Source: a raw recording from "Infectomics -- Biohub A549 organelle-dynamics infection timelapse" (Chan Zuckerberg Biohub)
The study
Live A549 human lung adenocarcinoma cells carrying fluorescent organelle reporters are imaged in 3D over time on Mantis, a correlative label-free and light-sheet microscope, uninfected or infected with virus. With this marker the record lists an uninfected control (well B1, 9 fields) and dengue virus at MOI 5 (well B2, 9 fields).

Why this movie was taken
It is one field of the uninfected control well (no virus or vehicle added), for comparison with infected wells. It was not chosen for any event and may be uneventful. Top panel: fluorescence, green = H2B (nucleus), magenta = CAAX (plasma membrane). Bottom panel: label-free phase of the same field, a single plane. No channel reports infection. 44 frames, 28.1 min apart, from 4 h to 24.13 h after the plate's other wells were infected (taking the archive's hours post perturbation as the first frame); 0.182 µm per pixel. Fluorescence is a projection that may not span the cells' whole depth, shown at fixed contrast with gamma 0.7; the brightest parts can saturate. Bleaching, drift and focus are uncorrected. Fields of one well can overlap.

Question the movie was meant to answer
How do the nuclei, plasma membrane and overall form of uninfected A549 cells behave over about 20 h, as a baseline for infected wells?

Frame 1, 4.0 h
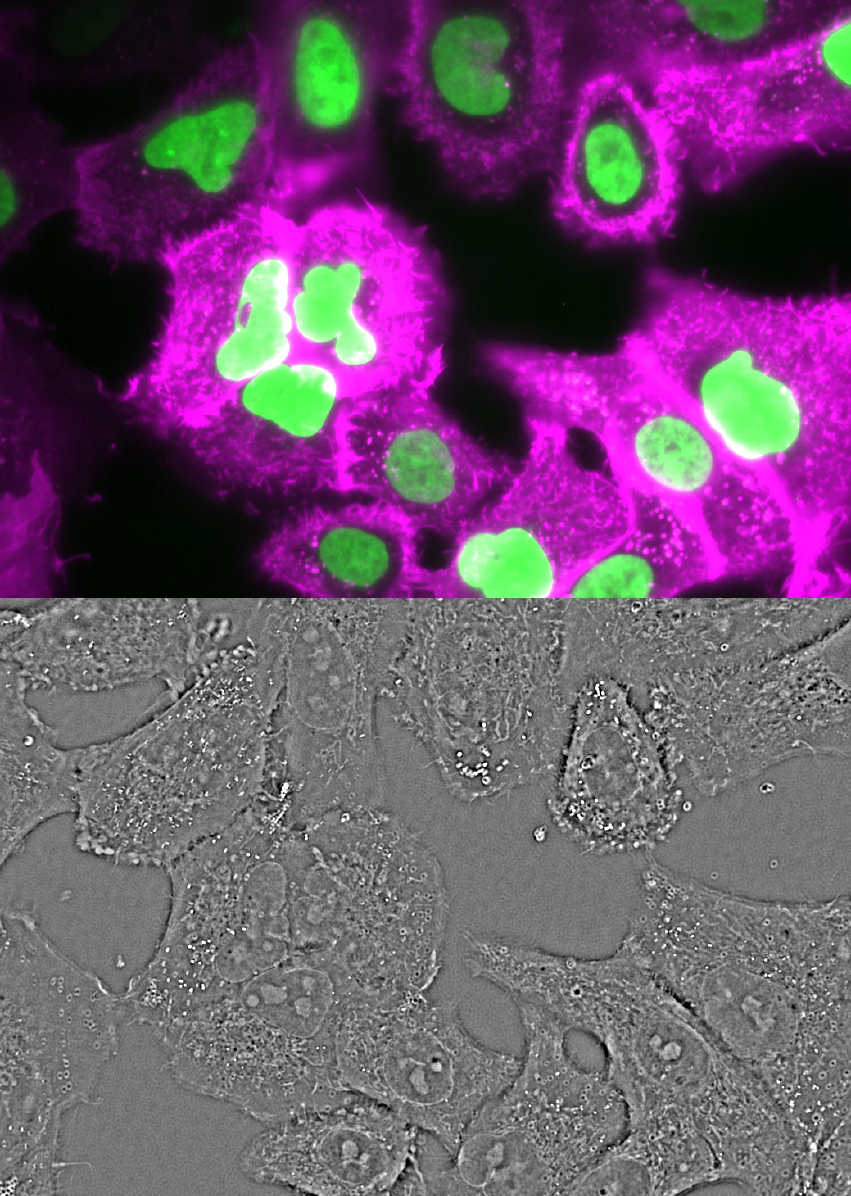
These are A549 cells, a lung adenocarcinoma line with alveolar type II-like features, growing as a loose, subconfluent epithelial sheet. H2B is built into nucleosomes, so its reporter shows chromatin and would reveal condensation, division or nuclear fragmentation. The CAAX tag is lipid-modified and anchors in the inner leaflet of the plasma membrane, so it outlines the cell surface and any membrane taken inside. With no virus added, this field asks how much these cells move, divide, change shape or die on their own over about 20 h.

At the start the cells are attached, spread and apparently all in interphase: no nucleus holds condensed chromosomes, and phase shows prominent nucleoli, as expected of cells making many ribosomes. CAAX marks short surface projections, probably microvilli and filopodia, bright seams where neighbours meet or overlap, and round cytoplasmic spots in the lower right group that are probably endosomes or macropinosomes. One compact, granule-rich cell with a ruffled margin is less spread than the rest. Several nuclei are indented, lobed or budded, notably the upper two of the three clustered left of centre and two bright ones in the lower right group, one with a bud and one two-lobed at the lower edge. Such irregularity is common in aneuploid cancer lines and here precedes any treatment. H2B level varies widely between cells, probably mostly through unequal reporter expression, so brightness is a poor guide to DNA content.

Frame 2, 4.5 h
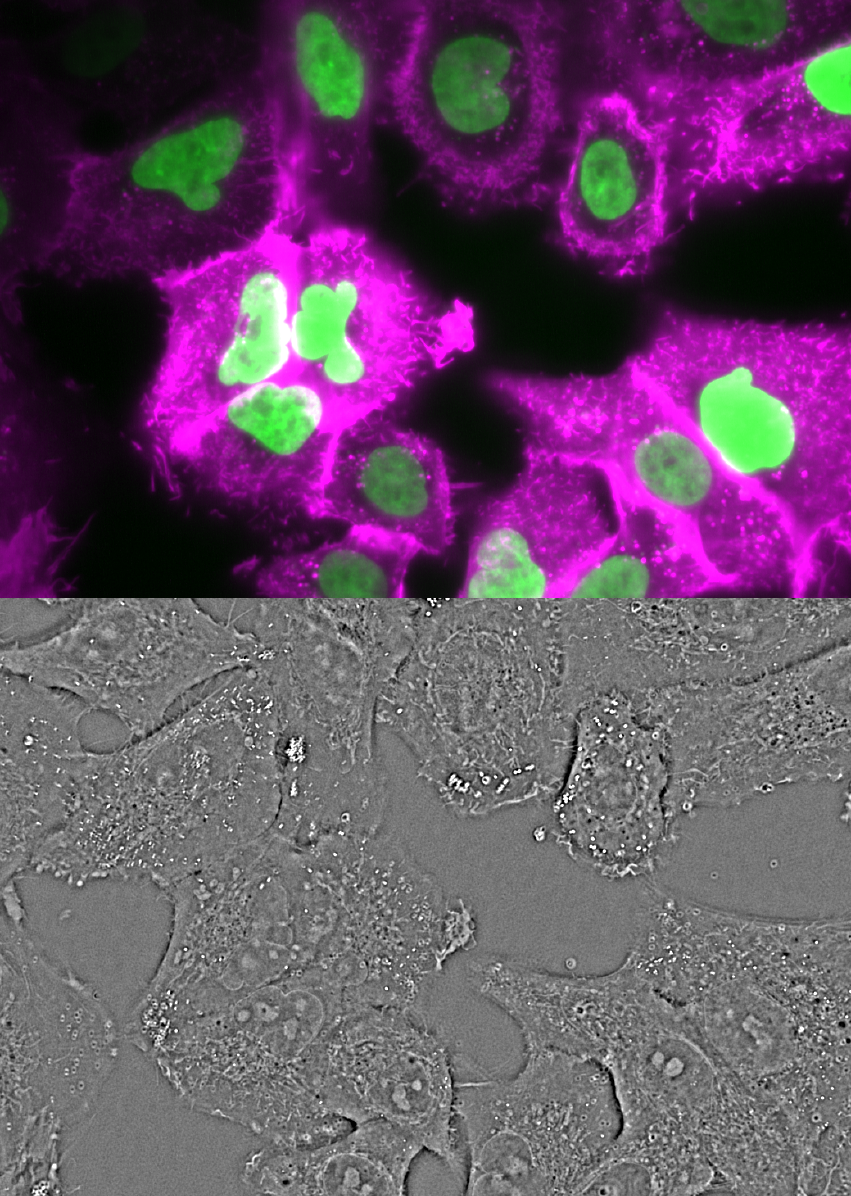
The sheet is remodelling its edges and contacts while the nuclei stay in interphase. The right-hand cell of the three-nucleus cluster has raised a compact, CAAX-rich tuft at its free edge. In phase it is a folded, high-contrast mass, so it is probably a dorsal ruffle or a lamellipodium folding back, driven by actin, rather than a flat advance. The smaller cell below has withdrawn its tapered tip from the lower right group and rounded its margin, leaving thin CAAX-positive strands in the gap. These look like retraction fibres, left where adhesions let go more slowly than the cell body contracts.

Within the lower right group, the small round opening between neighbours has closed, probably because their thin margins spread over it. The round CAAX spots there persist but are rearranged, consistent with moving endosomes. Lobes and buds remain on the irregular nuclei, so they are stable over half an hour. Nuclei look dimmer across the field, probably through bleaching or focus rather than H2B loss.

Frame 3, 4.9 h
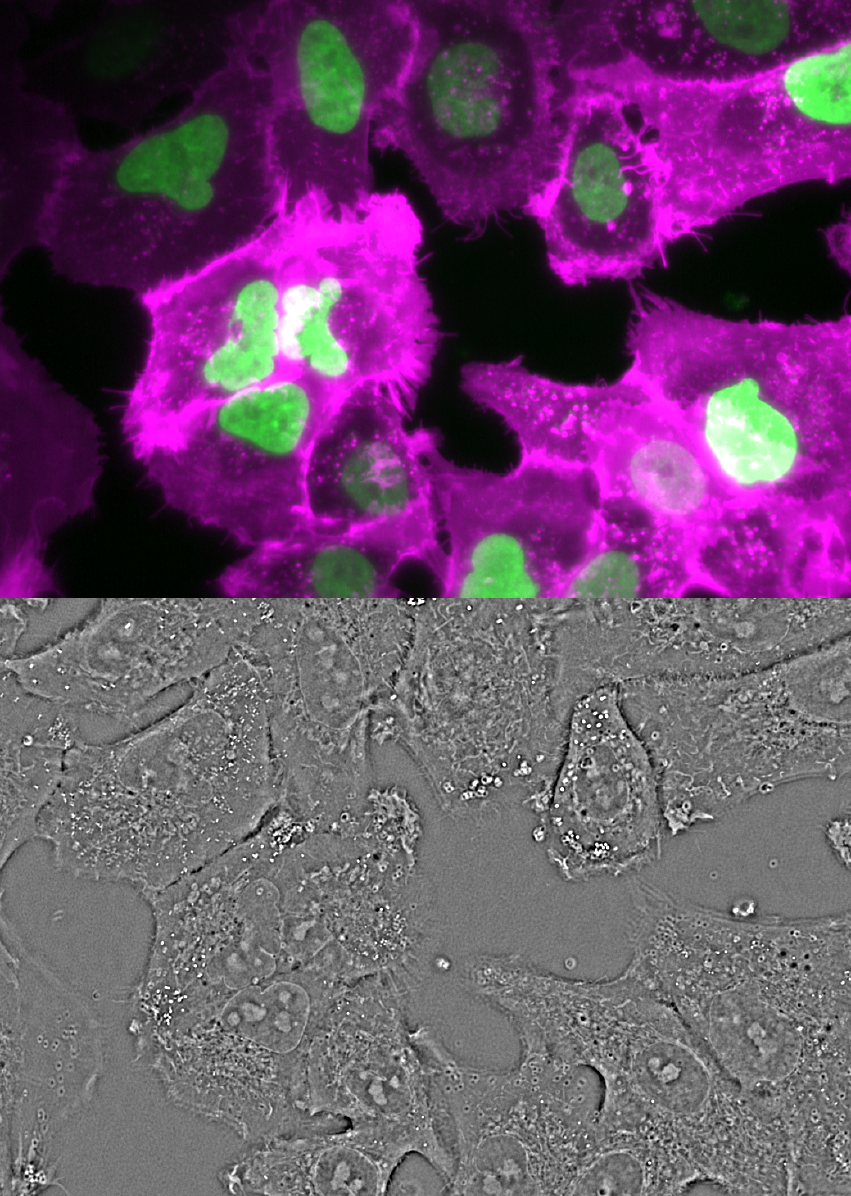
The free edges keep switching between ruffling, retraction and renewed contact, with no cell rounding for mitosis or dying. The right-hand cell of the three-nucleus cluster has lost its side tuft and drawn that margin back, leaving a fringe of fine CAAX-positive spikes, probably retraction fibres mixed with filopodia. A thick, folded ruffle now sits at its upper corner, so actin-driven protrusion has probably shifted around the cell. Below, the gap left by the smaller cell's withdrawal has narrowed until its margin meets the lower right group again, so that separation was brief.

The tapered cell of that group shows larger, clearer CAAX-positive vesicles, consistent with endosomes or macropinosomes. CAAX streaks across the smaller cell's nucleus are probably surface folds or perinuclear membrane; its nucleoli remain visible in phase, arguing against mitosis. At the top centre, an indented nucleus has turned mottled in H2B and shows no clear nucleoli in phase, which may be early chromatin condensation, though that cell is still spread. Spikes sharpen at many edges at once, so a focal shift toward the substrate may exaggerate their increase.

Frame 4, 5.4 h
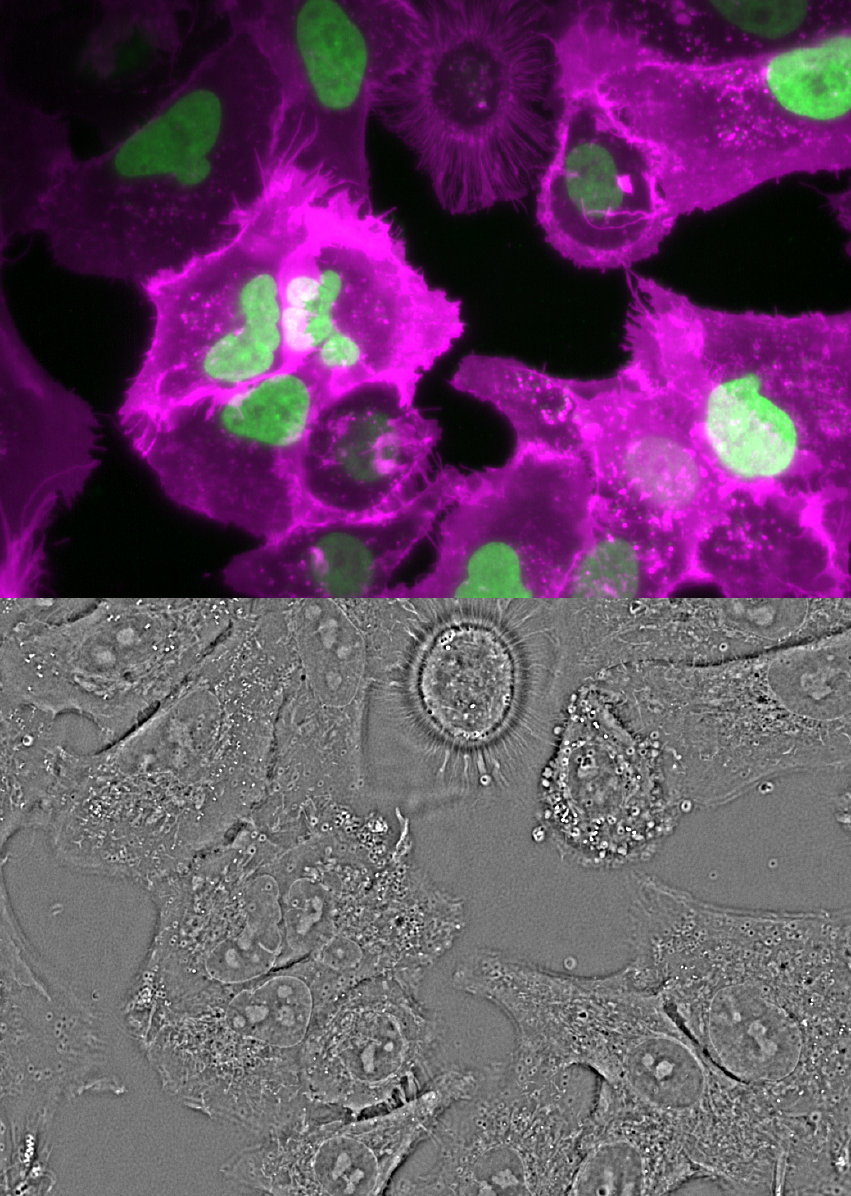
One cell, at the top centre, has rounded up from a spread sheet member to a near-sphere within 28 min, most likely on entering mitosis. Its body is now a smooth, refractile ball in phase, ringed by dense radial CAAX-positive retraction fibres that mark where it was spread. In other cells, mitotic rounding combines focal adhesion disassembly [PMC9106588] with rising actomyosin cortical tension and internal pressure [PMC4148660], while such fibres keep the cell anchored. The smooth, unblebbed outline favours mitosis over apoptosis, but no chromosomes are resolved: its H2B signal has almost vanished, probably because the chromatin rose above the projected depth. The mottled H2B already there at 4.9 h may have been prophase.

The right-hand cell of the three-nucleus cluster has replaced its spiky flank with a broad lamella pushing into the gap. The lower lobe of its nucleus is set off by a neck too narrow to resolve clearly here, so the nucleus is strongly pinched but need not be in two pieces.

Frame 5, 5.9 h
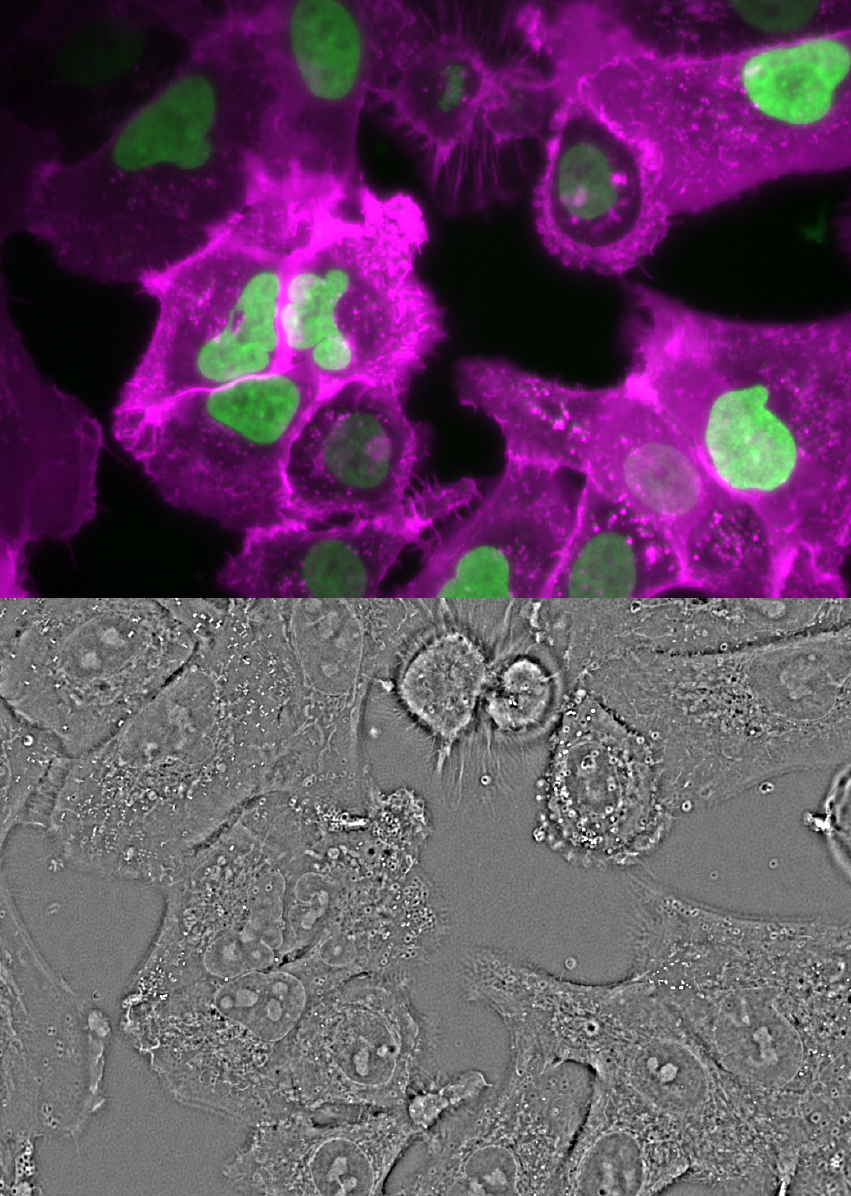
The rounded cell at the top has divided, which confirms mitosis. Within 28 min its single sphere has become two refractile bodies joined at a narrow waist, so anaphase and furrowing took place between frames. In other cells, a contractile actomyosin ring under RhoA control drives this pinching. The left daughter holds a small, irregular H2B mass, consistent with still-compacted chromatin. The right daughter shows no clear H2B, probably because its chromatin lies outside the projected depth, so equal segregation can't be judged. It also looks smaller, but tilt could explain that. Retraction fibres still anchor the pair, and abscission is unresolved.

The right-hand cell of the three-nucleus cluster has pulled back its lamella, its margin now crumpled into CAAX-rich folds with a thick ruffle at the upper corner. Its lower nuclear lobe is joined to the main nucleus by a neck.

A rounded, refractile cell has appeared at the right edge; its state is unclear. A faint smear in the H2B channel nearby lies over cell-free space, so it is probably floating debris and says nothing about that cell's chromatin.

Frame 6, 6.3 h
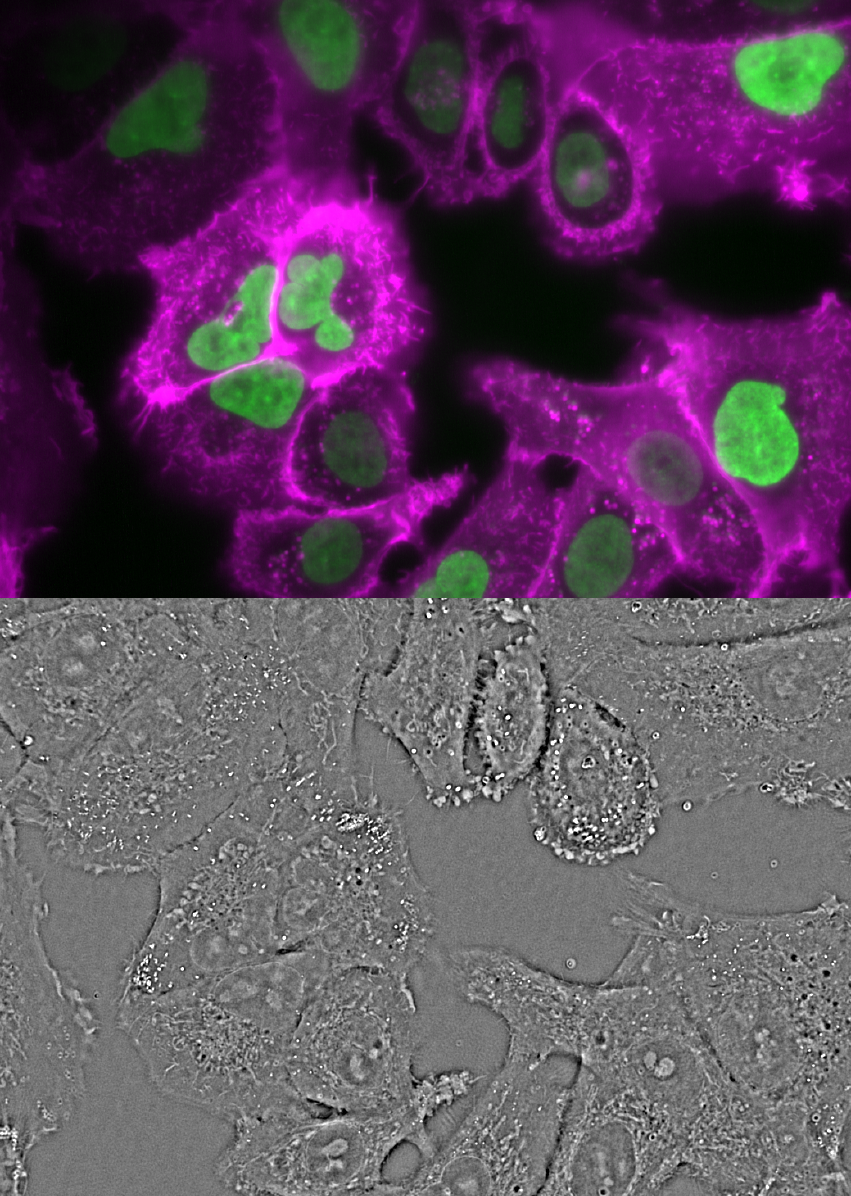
The two daughters at the top have left mitosis and are spreading again, about half an hour after their furrow was seen. The left one's compact chromatin has become a larger, smooth oval nucleus, and the right one now shows a narrower H2B-positive nucleus. This supports the depth explanation for its earlier missing signal. Chromatin decondensation and nuclear import probably drive this swelling as the envelopes re-form. Both daughters received chromatin and no stray fragment is visible, though equal shares can't be judged. The left cell has flattened further, while the right remains narrow and thicker-edged in phase. The radial retraction fibres are largely gone, probably covered or reabsorbed by advancing margins. CAAX lines their facing borders; abscission remains unresolved.

The right-hand cell of the three-nucleus cluster has flattened its crumpled flank, another reversible ruffling cycle. In the lower right group, the gap between neighbours has widened. The rounded cell at the right edge is no longer in view, so its fate is unknown.

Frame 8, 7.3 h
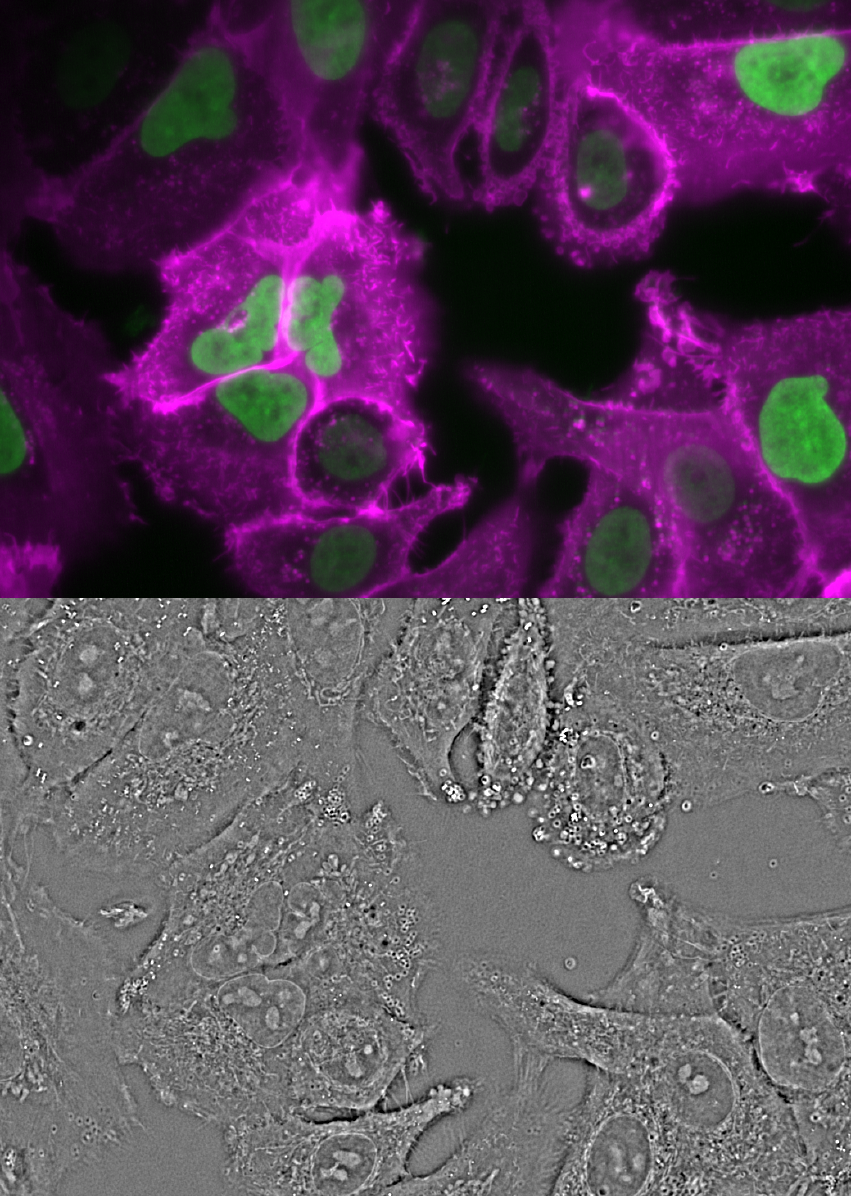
Actin-driven edge remodelling dominates this hour, with no new division or death in view. A wedge-shaped lamella extends into open space from the overlap between the bright-nucleus cell and the tapered cell: spikes and folds at 6.8 h become a tall CAAX-rich crest by 7.3 h, probably a ruffle lifting off the substrate. A CAAX ring on the wedge may be a macropinocytic cup. The stacked margins hide which cell owns it. The bright nucleus shifts the other way, so the wedge is not a sign of that cell migrating.

The right-hand cell of the three-nucleus cluster reached almost to the tapered cell at 6.8 h, then withdrew. The smaller cell below rounds its margin and peels from its lower neighbour, leaving retraction fibres; its intact nucleoli argue against mitosis. The gap in the lower right group keeps widening as its cell with the two-lobed nucleus pulls back: its nucleus slides out of view by 7.3 h, leaving its lamella and a stretched link to the tapered cell. At the left edge, a cell spreads inward and its nucleus enters view.

The daughters separate at their lower ends; the right stays narrow and thick-edged, so respreading is unequal. Abscission remains unresolved.

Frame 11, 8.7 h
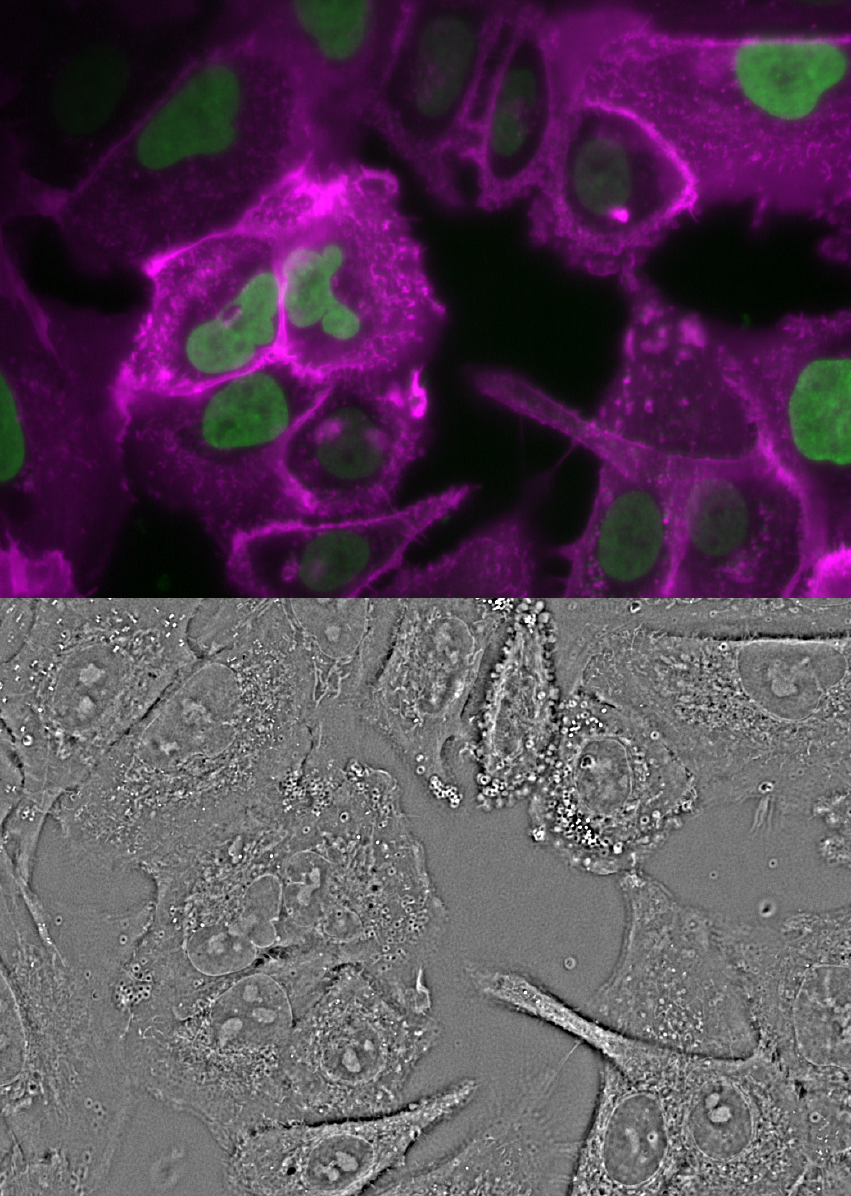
The cells keep testing the open space with short-lived ruffles, and one protrusion now makes a contact that holds for at least half an hour. The wedge loses its tall crest by 7.7 h as CAAX-positive rings and folds appear inside its outline. These move and become fewer by 8.7 h, consistent with ruffles closing into macropinosomes that are then processed, though surface folds could look similar. By 8.2 h its tip reaches the compact granule-rich cell, and the contact holds at 8.7 h. A sharp border separates the wedge from the tapered cell lying over its base.

The tapered cell thins its process to a narrow arm as its broad link across the gap, to the retreating cell with the two-lobed nucleus, shrinks to one thread, probably a retraction fibre. Two CAAX-rich ruffles, on the right-hand cell of the three-nucleus cluster at 7.7 h and below the upper right cell at 8.2 h, each vanish by the next frame.

The smaller cell respreads with nucleoli intact, further evidence that its rounding was not mitotic. The daughters remain unequal; no division or death is visible.

